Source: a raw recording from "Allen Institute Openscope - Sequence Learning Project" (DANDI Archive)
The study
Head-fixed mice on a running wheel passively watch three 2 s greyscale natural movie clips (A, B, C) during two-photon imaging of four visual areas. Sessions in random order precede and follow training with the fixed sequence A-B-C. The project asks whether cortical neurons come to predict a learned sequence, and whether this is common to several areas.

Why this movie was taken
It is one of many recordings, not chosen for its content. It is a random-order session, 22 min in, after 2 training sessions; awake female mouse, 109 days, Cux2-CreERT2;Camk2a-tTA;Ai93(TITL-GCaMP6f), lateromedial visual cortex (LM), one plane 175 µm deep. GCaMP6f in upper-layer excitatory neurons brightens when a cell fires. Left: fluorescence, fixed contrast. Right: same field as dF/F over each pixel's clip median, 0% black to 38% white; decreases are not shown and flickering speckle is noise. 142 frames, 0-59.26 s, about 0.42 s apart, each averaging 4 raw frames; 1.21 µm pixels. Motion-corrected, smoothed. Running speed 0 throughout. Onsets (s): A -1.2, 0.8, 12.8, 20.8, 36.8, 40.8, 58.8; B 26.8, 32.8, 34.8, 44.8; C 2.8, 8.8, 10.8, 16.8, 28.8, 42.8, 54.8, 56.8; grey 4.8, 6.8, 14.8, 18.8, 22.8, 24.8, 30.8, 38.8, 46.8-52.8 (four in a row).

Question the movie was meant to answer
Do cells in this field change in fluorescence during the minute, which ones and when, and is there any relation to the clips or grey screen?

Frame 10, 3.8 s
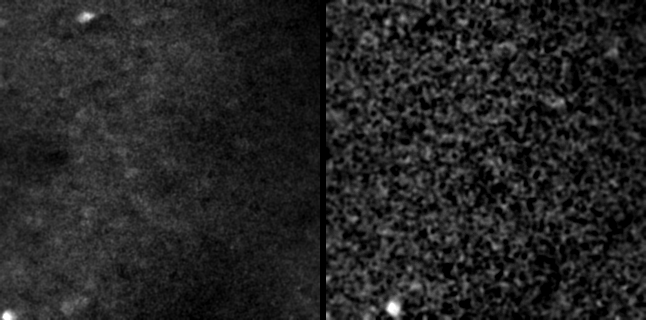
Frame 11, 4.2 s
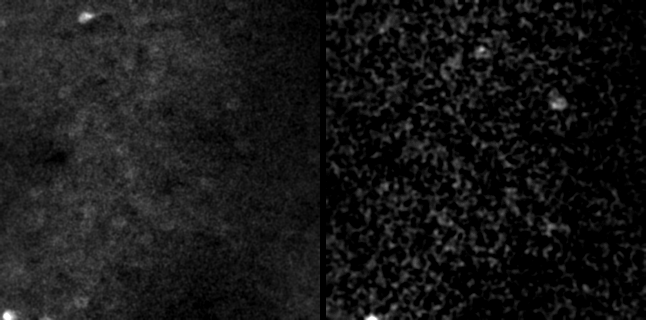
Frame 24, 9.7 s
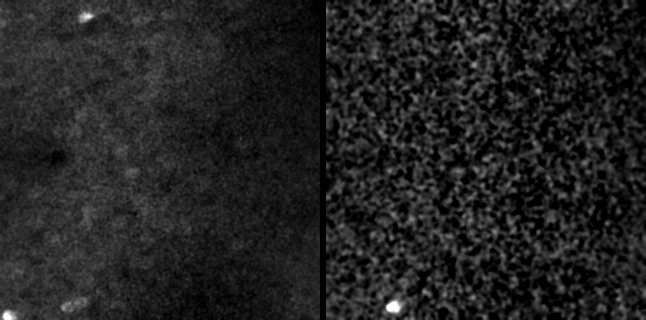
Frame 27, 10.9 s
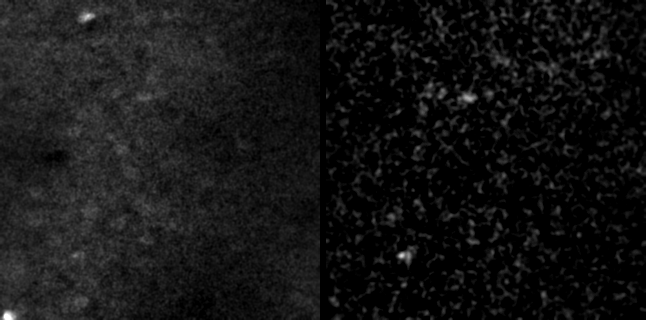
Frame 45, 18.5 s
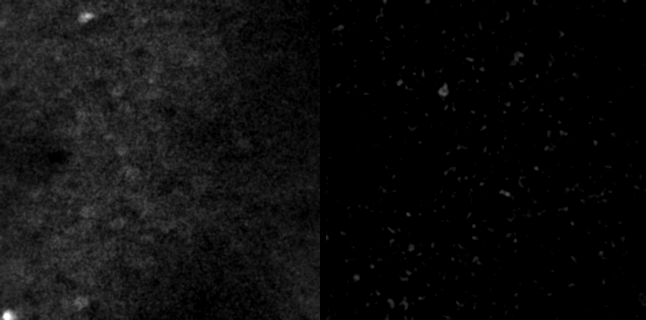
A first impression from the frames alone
The field-wide signal about 0.9-1 s into C is high in some presentations and very low in a repeat, while the C neuron still fires. At 3.8 s (about 1.0 s into C) and 9.7 s (0.9 s) dF/F is raised across the field. At 11.8 s, also about 1.0 s into C but in an immediate repeat, the field is nearly dark although the C neuron remains bright; at 43.7 s (0.9 s) it is moderate. This weakens my summary's claim that the field follows a repeatable course in each clip, at least for C, though clip B looks high at 0.5-0.8 s in all four presentations. The dissociation could mean that shared input or neuropil adapts to repetition or follows brain state, while one soma keeps its tuning (inference). Small axial movement, haemodynamic absorption or illumination changes could also alter the field signal.

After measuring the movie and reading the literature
Probable screen light explains repeatable whole-field brightness
In one minute of film watching, the whole picture brightened and dimmed in much the same way each time a clip played, probably because a little screen light reached the detector (not directly tested), and a separate slow change early in the minute, not the repeat of the clip, made two of eight showings of clip C look brighter.

Untested first: there was no clip luminance, laser-off recording, pupil or z estimate, so the causes below are inferred.

A neuron at the lower left of this LM field fires in 8 of 8 showings of clip C and in no other stimulus of the minute (peaks 38-95% against at most 5%). The first reader noticed that the rest of the field, about 1 s into C, was bright in two showings and dark in an immediate repeat. The pixels confirm this: +5.1% and +4.4% against -2.0%. But the odd ones out are the two early showings, not the repeat. Two later showings after grey are about as low, and the grey screens between the early showings are raised too. Other movies give no consistent effect of repeating C.

The field separates into two parts. One is locked to the clips. In 4 of 6 movies (three LM sessions of this mouse, PM of a second) it is spatially uniform: in the main movie, bright regions are 1.38 times brighter but respond 0.86 times as much. In one vessel profile it is 86% of its surround, whereas the unlocked part is 50%. Its time course agrees across the five LM and PM movies (r 0.88-0.98), without measurable relative delay in the three not used for the template. Calcium in neuropil should weaken where there is less labelled tissue; light added at the detector should not. Monitor light is therefore the likeliest source, a known hazard (PMC9041195). Against it, the V1 movie scales with fluorescence and has a much smaller C swing, deep LM is partly graded, and no monitor banding was found. Real neuropil responses are thus present at least in V1.

The other part is proportional to fluorescence and little locked to clips: 8-10% up at the two bright C frames, 6% down at the repeat. Brain-state neuropil activity would fit, since coherent, state-dependent neuropil is established in V1 (PMC5519560), but axial movement and laser drift remain possible.

Once this part is removed, each C showing is predicted from the others at r 0.95, with the zero-light level fitted without C. That figure depends on the level: 0.89-0.95 between 400 and 640 units, 0.49 at zero. So the reader's doubt that C has a repeatable course is probably wrong for this movie, its adaptation idea is unsupported, and its brain-state idea is plausible.

Averaging and sampling did not create the difference, since the key frames differ by 0.01 s in phase, but the right panel hides decreases and exaggerates the darkness. The result is ordinary; its use is as a caution to test for additive light before reading whole-field dF/F as neuropil in these recordings.

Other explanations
- Repeat adaptation of shared input or neuropil with the soma spared (0.05). For: the repeat at 10.8 s is lower than the presentation before it; mean residual over all clips is lower for repeats in main (-0.66, n 4, against +0.24, n 14) and V1 (-0.45, n 11, against +0.33, n 13). Against: C at 16.8 s and 54.8 s, not repeats, are as low; the second C repeat is near the others (-0.29); three other movies with repeats show none (+0.06, +0.05, +0.09; n 2, 3, 7).
- The locked signal in LM/PM is genuine neuropil calcium (0.22). For: mouse V1 neuropil is visually driven and coherent across the field; the V1 movie here scales with fluorescence; deep LM is partly graded. Against: uniform amplitude in dark areas, near-equal amplitude in the vessel, the same time course and zero relative lag in LM and PM of two mice.
- Axial movement for the slow part (0.15). No z estimate. Lateral shifts are at most 0.2 px and unrelated to gain (|shift| r 0.02, dx r 0.22); fine spatial pattern of the raised epoch has split-half r 0.08, a weak test.
- Laser power or haemodynamics for the slow part (0.2). A laser drift would also be proportional to fluorescence; not excluded.
- Bleaching or display scaling (<0.02). No monotonic trend, contrast fixed.

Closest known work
- PMC9041195 (opened by keyword), the nearest. Same: states that stimulation light can interfere with two-photon detection and give light artefacts in the image; offers time-interleaving. Differs: zebrafish and fly, LED stimulator, no movie clips or neuropil analysis. Left as new: only a case report that an additive-looking clip-locked offset is present in 4 of 6 excerpts of this dataset.
- PMC5519560 (opened by keyword). Same: visually driven, coherent, state-dependent neuropil in mouse V1; vessel-to-neuropil signal ratio typically 0.6. Differs: gratings, V1 only; the passages read do not test additive light or repetition. Its 0.6 is near the 0.50 of the unlocked part here and below the 0.86 of the locked part (different microscopes and vessels).
- PMC10089923 (not opened; abstract). Arena light timed to the end of each line scan.
- PMC10192216 (opened by keyword). Same programme; nothing matching in the passages returned.

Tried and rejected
- Row-banding from monitor flicker: row and column noise are equal in every clip. This does not support stray light; averaging four raw frames may hide banding.
- First slope of total response on brightness looked gain-like (0.89 in main) because it mixed the two components; separated, the locked slope is -0.18 to -0.22 and the unlocked 1.8 to 2.3.
- Absolute onset latency: in 16014701 frames stamped 0.02-0.09 s before A onset have already risen. Each frame spans about 0.42 s and I do not know whether the stamp is its start, so latency cannot separate light from calcium. The template includes this session, so its zero lag and that of 16014717 are not independent.
- Lag of the slope term (0.65-0.95 s where defined): correlations only 0.13-0.38, too weak to use.
- Cell amplitude against field, n=8: Spearman 0.10, p 0.82; against slope term 0.43, p 0.29.
- Lateral motion against gain: no relation.
- Source processing: four-frame averaging and 0.42 s sampling add phase error because C falls steeply after 1 s, but frames 10 and 29 differ by only 0.01 s. The right panel hides decreases, which makes frame 29 look emptier than it is. The clip median sets zero but cannot create the difference. Authors' motion correction cannot add a uniform offset.

